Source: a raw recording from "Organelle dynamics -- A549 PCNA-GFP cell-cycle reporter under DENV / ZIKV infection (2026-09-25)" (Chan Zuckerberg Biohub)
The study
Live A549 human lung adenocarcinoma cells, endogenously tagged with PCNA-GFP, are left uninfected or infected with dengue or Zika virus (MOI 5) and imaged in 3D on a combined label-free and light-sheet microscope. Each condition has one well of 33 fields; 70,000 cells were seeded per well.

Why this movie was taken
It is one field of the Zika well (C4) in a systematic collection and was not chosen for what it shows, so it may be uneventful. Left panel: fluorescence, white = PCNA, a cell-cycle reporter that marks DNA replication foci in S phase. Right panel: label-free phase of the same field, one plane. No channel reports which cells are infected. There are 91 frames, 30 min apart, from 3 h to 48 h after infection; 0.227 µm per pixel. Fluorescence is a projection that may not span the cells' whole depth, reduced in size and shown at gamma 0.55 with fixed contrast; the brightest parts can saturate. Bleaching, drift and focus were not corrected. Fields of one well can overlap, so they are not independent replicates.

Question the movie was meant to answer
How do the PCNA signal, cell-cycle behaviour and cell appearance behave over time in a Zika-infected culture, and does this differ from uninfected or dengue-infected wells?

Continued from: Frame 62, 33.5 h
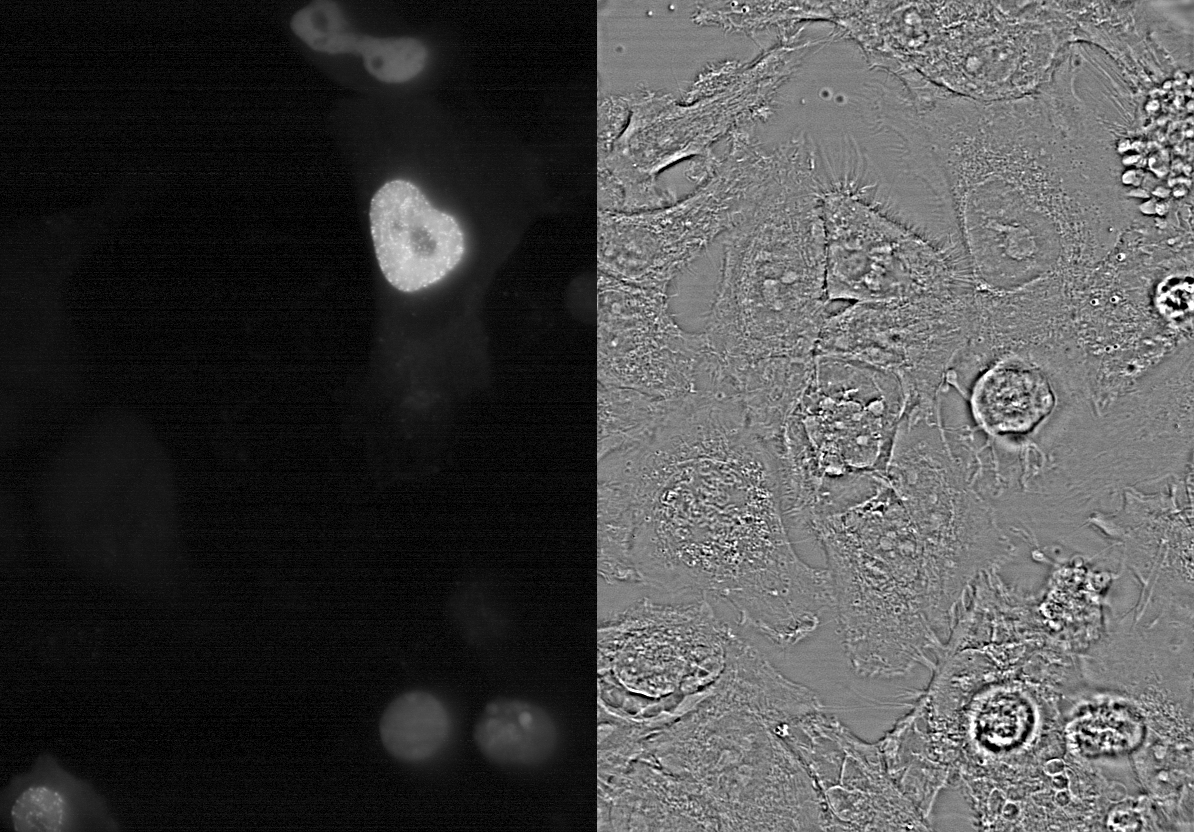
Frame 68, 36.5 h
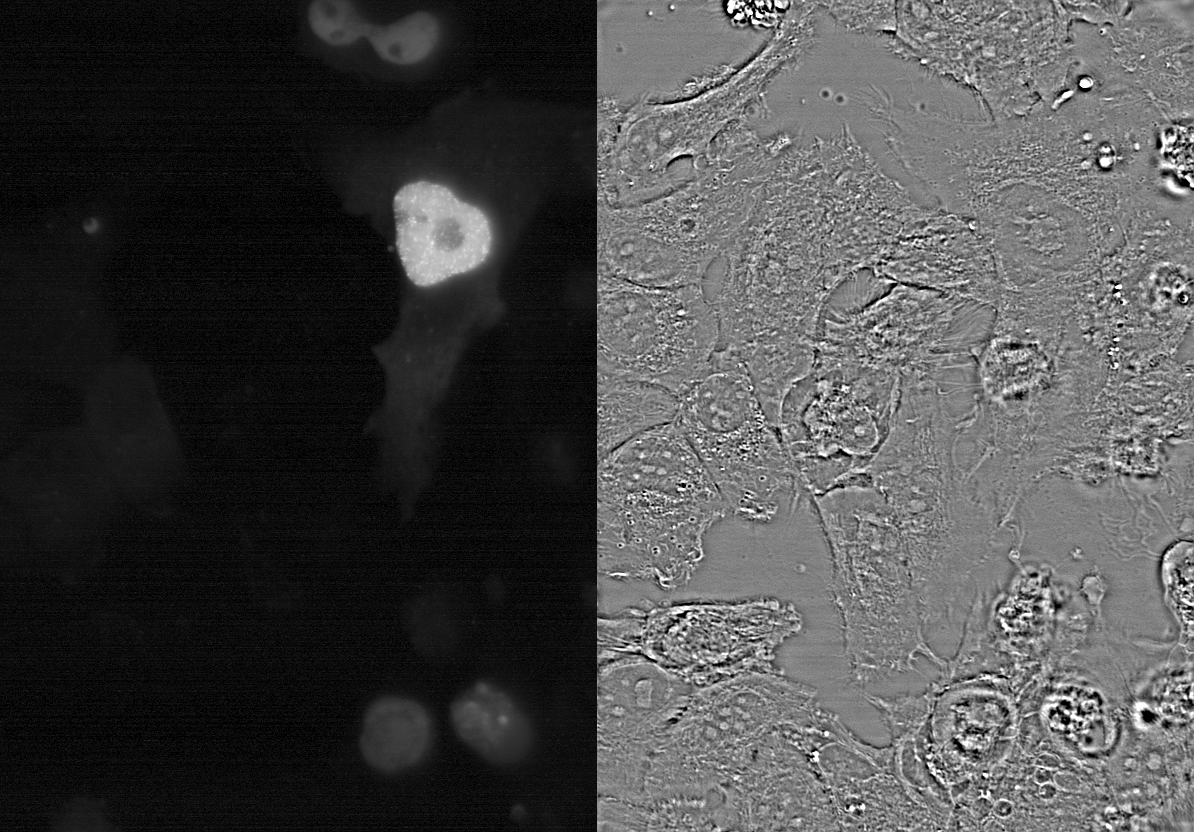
Division continues alongside the probable deaths, with three in this interval. A faintly labelled cell left of centre, still spread at 33.5 h, was two apposed refractile bodies by 34.0 h. By 34.5 h both were flattening, and each now has a nucleus with nucleoli. Faint PCNA filled the parent fairly evenly at 33.5 h, so its envelope may already have broken down.

The polygonal cell above the centre probably divided too. Its dense bar formed a clear oblique plate at 34.0 h, broke up by 34.5 h, and by 35.0 h a new oblique cleft crossed its ground, with flattening cells on either side. A lower-margin cell contracted at 34.5 h, was two bodies split by a deep cleft at 35.0 h, and was respreading by 35.5 h. Rapid exit argues against mitotic arrest as a general effect here.

The formerly elongated cell has drawn out a narrow tail behind a broad front, so it is probably repolarising. Its interior and rim foci persist faintly after 19 h, a long S phase in which slow or stressed replication is possible.

A blebbed body persists at the top margin from 34.5 h, and the right-of-centre corpse has shrunk, so loss continues; the upper nucleus's lobes remain bridged.

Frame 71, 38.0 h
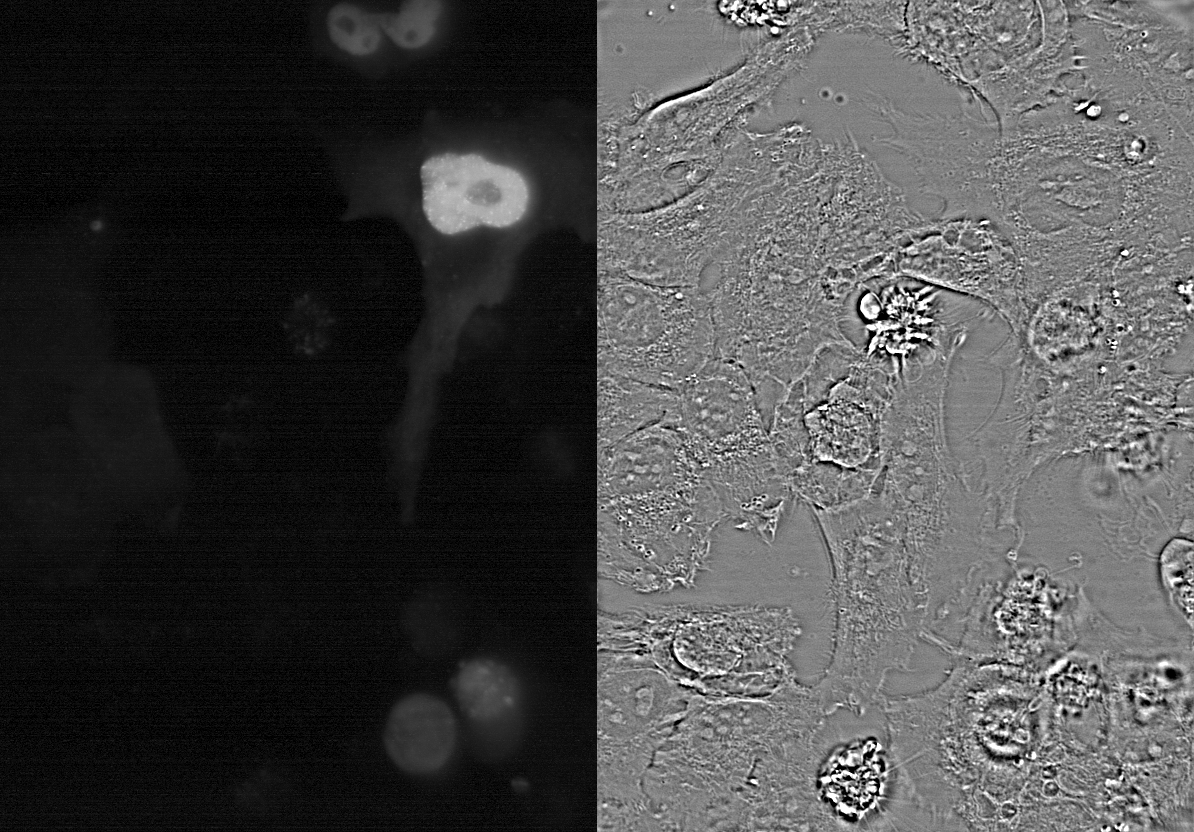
Two more spread, apparently unlabelled cells have probably begun to die. Between 36.5 and 37.0 h, the central cell contracted into a spiky, refractile body with one large bleb, while a cell at the lower margin erupted into a broad cluster of blebs that had compacted by 37.5 h. Neither shows a plate or furrow, so actomyosin-driven apoptotic contraction fits better than mitosis, with no death marker to confirm it. Faint speckles over the central body could be concentrated residual PCNA or autofluorescence. Neighbouring cells remain spread, so loss is still cell by cell; Zika cytotoxicity stays plausible but untested.

The formerly elongated cell now migrates again: its nucleus advanced by roughly half a length as its tail narrowed, supporting repolarisation. Its PCNA foci have become finer and less prominent against the nucleoplasm, perhaps as its last forks finish after 20.5 h, though focus or nuclear reshaping could contribute.

The upper nucleus's lobes have drawn closer together, so the constriction is not progressing steadily toward separation.

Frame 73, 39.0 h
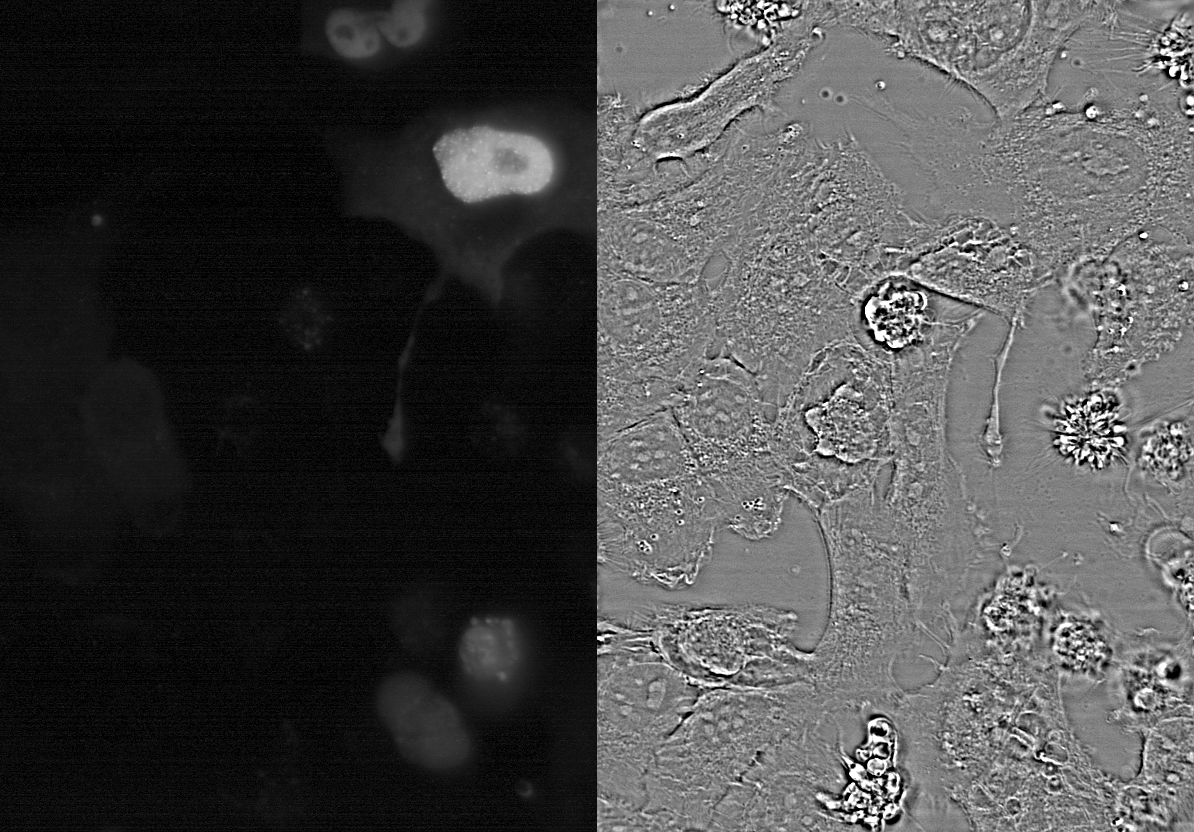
The formerly elongated cell is releasing its rear while the last traces of S phase remain. Its broad tail collapsed into a thread by 38.5 h with the tip almost fixed. By 39.0 h the tip had let go and moved forward, ending in a small bulb, while the nucleus advanced by about a third of its length over the hour. This fits actomyosin tension overcoming the rear adhesions. PCNA foci persist only as sparse, faint points, mainly in the trailing part of the nucleus and at its rim, little stronger than the texture before S phase. This supports the idea that its last forks are finishing, about 21.5 h after onset.

Two more cells have probably begun to die. By 38.5 h a spread cell to the right of this tail had contracted into a blebbed body, baring its ground, and another had blebbed at the upper right margin. Both are compact by 39.0 h, with no sign of division. The lower-margin body is breaking into large vesicles, perhaps apoptotic fragmentation. Loss appears to be accelerating here, though attributing it to Zika still needs the uninfected wells.

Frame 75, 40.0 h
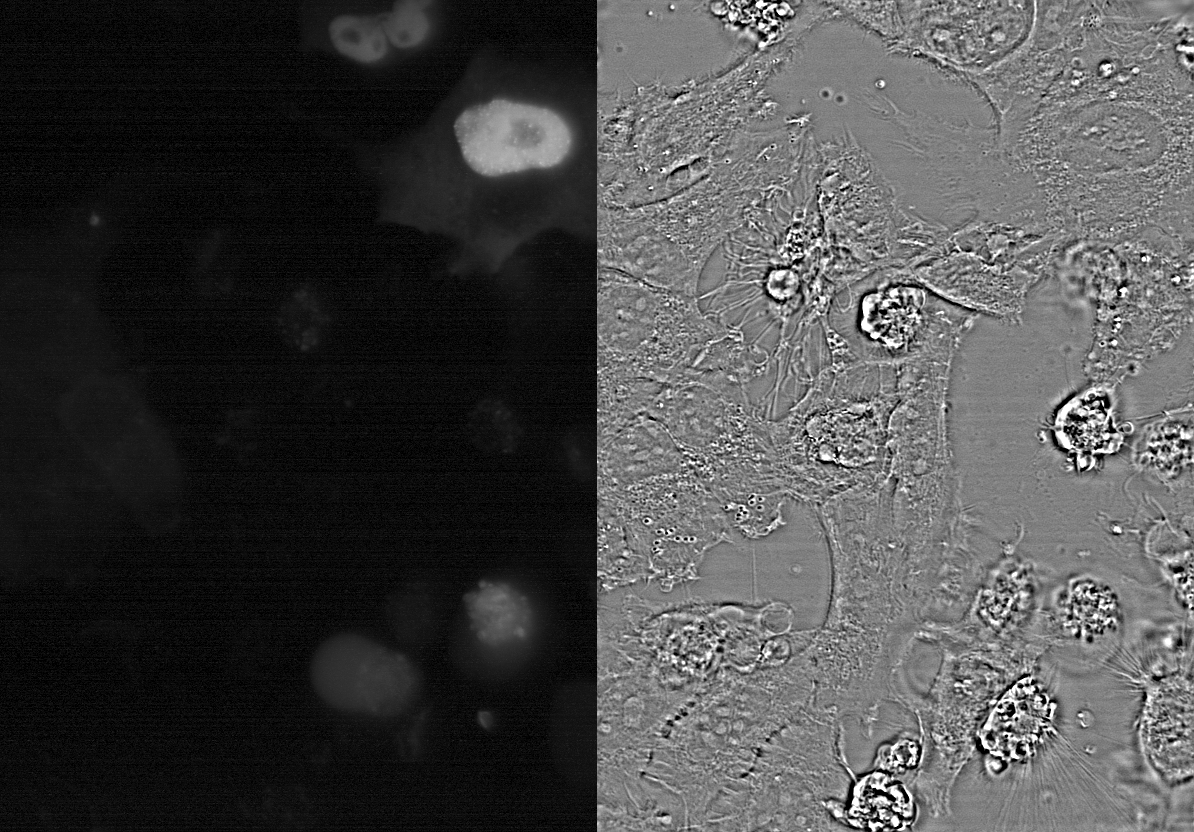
Probable cell death now claims three more spread cells within an hour. By 39.5 h the cell just left of the central blebbed body has collapsed into a narrow strand with a small refractile sphere, leaving a wide fan of retraction fibres. By then a ruffled cell beside the lower-left gap has thrown out large, clear blebs, which persist but look paler at 40.0 h, perhaps as it swells. At the lower right, a spread cell contracts by 40.0 h onto long fibres. None shows a plate or furrow, so apoptosis-like contraction fits better than mitosis. Zika cytotoxicity is plausible, but spread neighbours remain, including a contracted upper-left cell that appears to respread.

The body to the right of the migrating cell's former tail loses its dense blebs, repeating the earlier progression.

The migrating cell withdraws most of its freed tail by 39.5 h and nearly all by 40.0 h, as elastic recoil and actomyosin tension would predict. Most of its nuclear PCNA is now smooth, with small puncta left mainly in the trailing part and at the rim, so S phase is probably nearly complete after 22.5 h.

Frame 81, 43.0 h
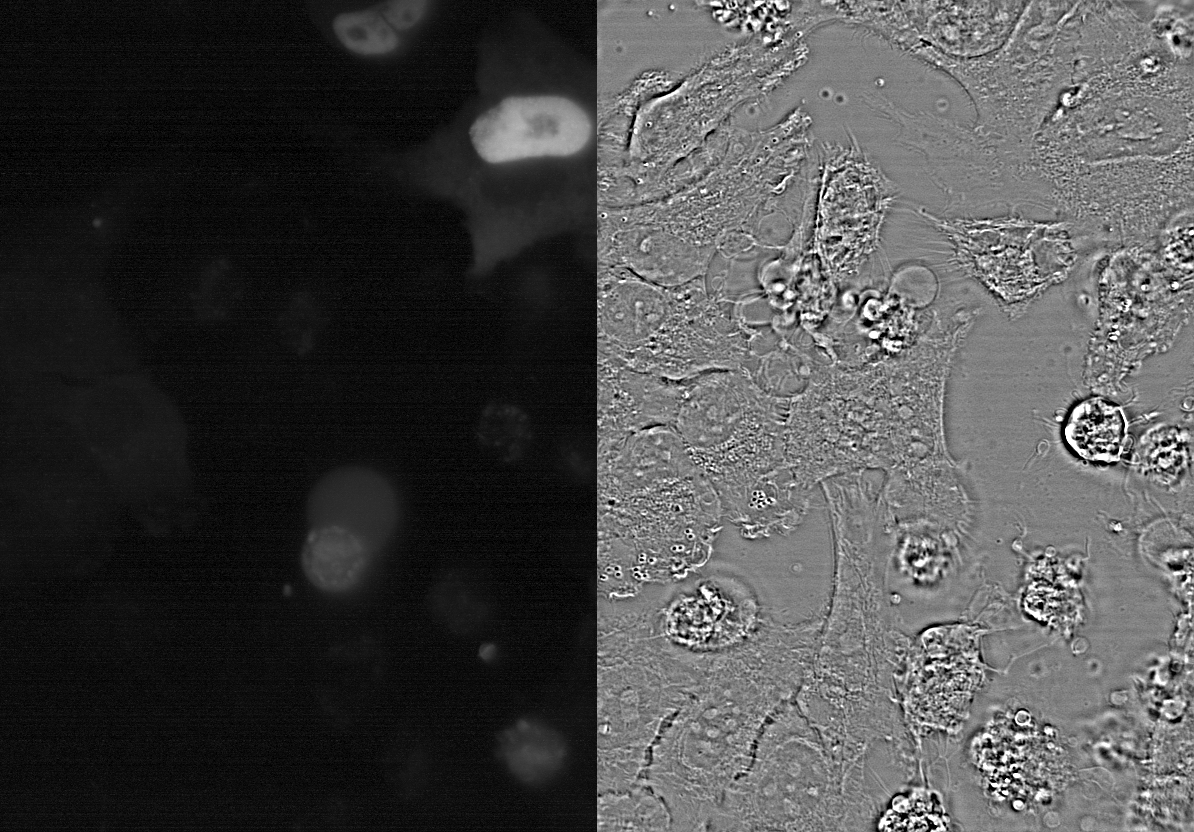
The dying cells are passing from contraction into swelling. The central blebbed body produced a large, clear balloon by 41.5 h, the collapsed cell to its left became a cluster of vesicles, and the cell beside the lower-left gap shrank within a smooth, pale envelope. This fits failing volume control and membrane lifting off a broken cortex, probably secondary necrosis after apoptosis. One dead sister is a granular remnant joined to a smooth balloon that holds diffuse PCNA, so its membrane has not fully leaked; its jump across the field by 43.0 h confirms lost adhesion.

Contraction still recruits new cells. A spread cell right of the central body pulled back onto tethers by 41.5 h, and one at the lower right contracted by 42.5 h. Neither has blebbed clearly, so their fate is open.

The migrating cell advances slightly and has probably finished S phase. The last PCNA puncta, at the trailing rim, faded between 41.0 and 43.0 h, leaving smooth nucleoplasm about 25 h after onset; its signal is not saturated, so bright foci would still show. Remaining central cells stay spread.

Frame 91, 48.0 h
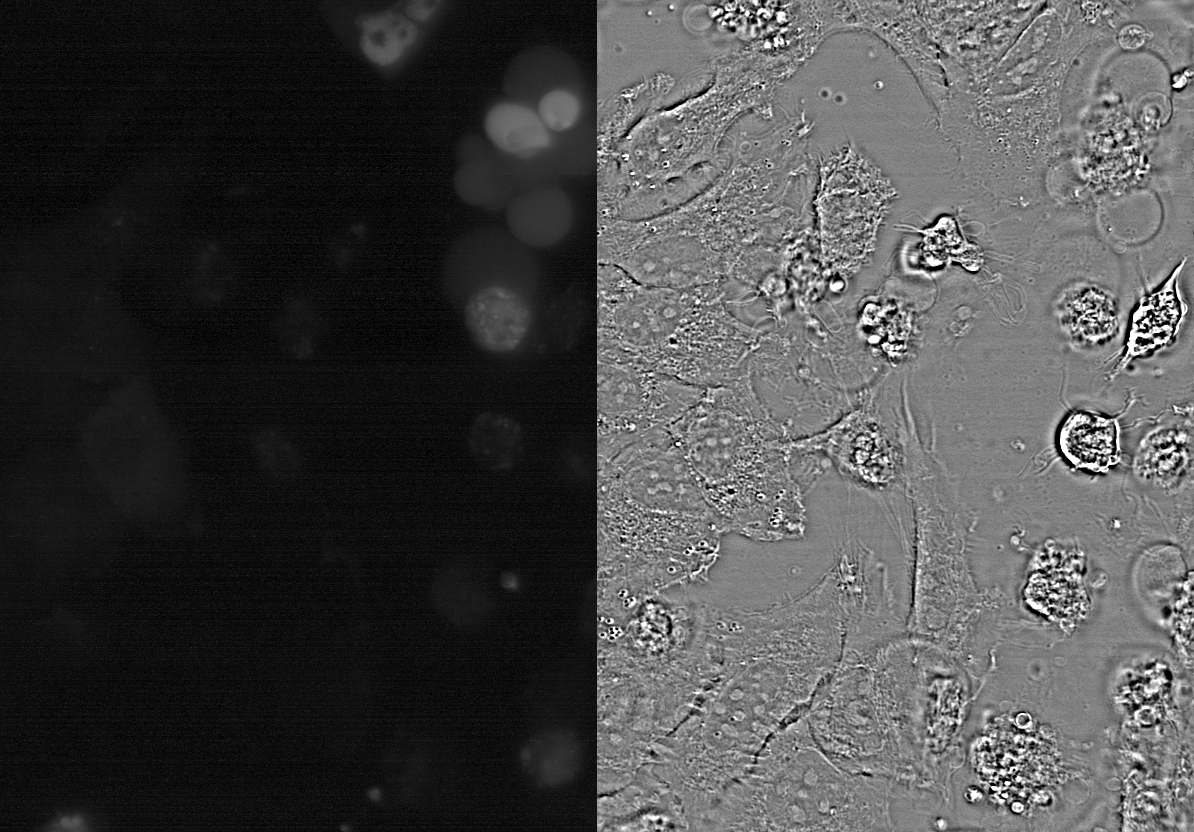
The migrating PCNA-rich cell has probably died without dividing, about 29 h after entering S phase. It kept a smooth, intact nucleus until 46.0 h, consistent with S phase having ended. By 46.5 h it had contracted and blebbed, with its nuclear PCNA broken into a row of lobes, and by 47.0 h PCNA was packed into bright spheres and an irregular clump, suggesting nuclear condensation and fragmentation. By 48.0 h it had ballooned; diffuse PCNA still fills the swellings, so they are not fully permeable. Stressed replication may have contributed, but infection remains untested.

The contracted cell right of the central body did not recover, collapsing into blebs by 44.0 h, and the lower-right one swelled inside a clear envelope. The central cell with heaped perinuclear cytoplasm, which had stayed attached since 28.0 h, collapsed onto fibres by 43.5 to 44.0 h, and an elongated survivor now occupies part of its ground.

Left-hand cells remain spread, and the upper bilobed nucleus stays smooth about 34 h after losing its foci, favouring a long gap phase or arrest. Extensive loss fits Zika cytotoxicity, pending comparison with uninfected wells.

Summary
PCNA-GFP reports replication because PCNA, diffuse in gap phases, gathers at active sites in S phase. The A549 cells first migrated, replicated and divided normally: an unlabelled-looking cell divided by 6.5 h and its daughters respread. The upper labelled cell's foci coarsened by 11.0 h and vanished by 14.0 h, as when forks finish. The lower cell completed S phase by 16.5 h, rounded, and divided between 20.5 and 21.5 h. Its daughters contracted and blebbed at 26.0 and 29.5 h, probably dying.

From about 27 h, similar contractions spread cell by cell, more often from 36.5 h. Cells pulled back on retraction fibres, blebbed, then often ballooned, probably as actomyosin contraction gave way to failing volume control. Division nevertheless continued: a left-margin cell near 30.0 h, and three cells between 34.0 and 35.0 h. The brightest PCNA cell entered S phase near 17.5 h. Its foci weakened from 32 h, lasted as sparse puncta until 41 to 43 h, and the cell collapsed by 46.5 h. At 48.0 h debris dominates the right side, while many left-hand cells remain spread.

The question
Partly. PCNA passed through recognisable focus patterns (to 16.5 h in two cells), and mitoses were completed (6.5, 21.5, 30.0 and 34.0–35.0 h, probably others), so there was no general cell-cycle block. One S phase was long (17.5 to about 41–43 h), and another nucleus stayed smooth to 48.0 h. Appearance changed from spread cells (3.0–22.5 h) to widespread blebbed and ballooned bodies (36.5–48.0 h).

Sampled frames of a few other fields help. Three uninfected fields filled in and remained mostly spread to 48 h, with labelled cells still dividing or replicating; a second Zika field showed the same widespread collapse; one dengue field had scattered deaths among mostly spread cells. The late loss is therefore not explained by imaging alone and fits Zika cytotoxicity, which is known in A549 cells (PMC9431523). Each condition is one well, however, and infection was unmarked. The PCNA behaviour is less distinctive: an uninfected nucleus kept foci for at least 14.5 h, and another stayed smooth for at least 24 h. Small clustered vacuoles, seen here near 18–26 h, also occur in uninfected cells.

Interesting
First, the brightest PCNA cell kept foci for about 24 h and died without dividing. Replication stress is possible, but its unusually high PCNA could itself slow S phase. The long duration is moderately secure; the cause is unknown. EdU pulses, γH2AX and viral NS3 staining across PCNA levels, including uninfected cells, would test this.

Second, both sisters of the slow mitosis died within hours, one without restoring nuclear PCNA, whereas other cells here divided quickly and respread. This suggests inherited damage, failed nuclear rebuilding or shared infection. The link is tentative from one pair. A lamin or nuclear-import reporter, chromosome imaging and lineage tracking with endpoint NS3 staining could separate these.

Third, the upper nucleus stayed without foci for about 34 h and became bilobed, yet was not visibly dying. G2 arrest is likely but unproven, and the nucleus was partly outside the field for long periods. DNA content, cyclin B1, p21 and lamin staining would test arrest and explain the constriction, with NS3 staining showing whether it resisted infection.

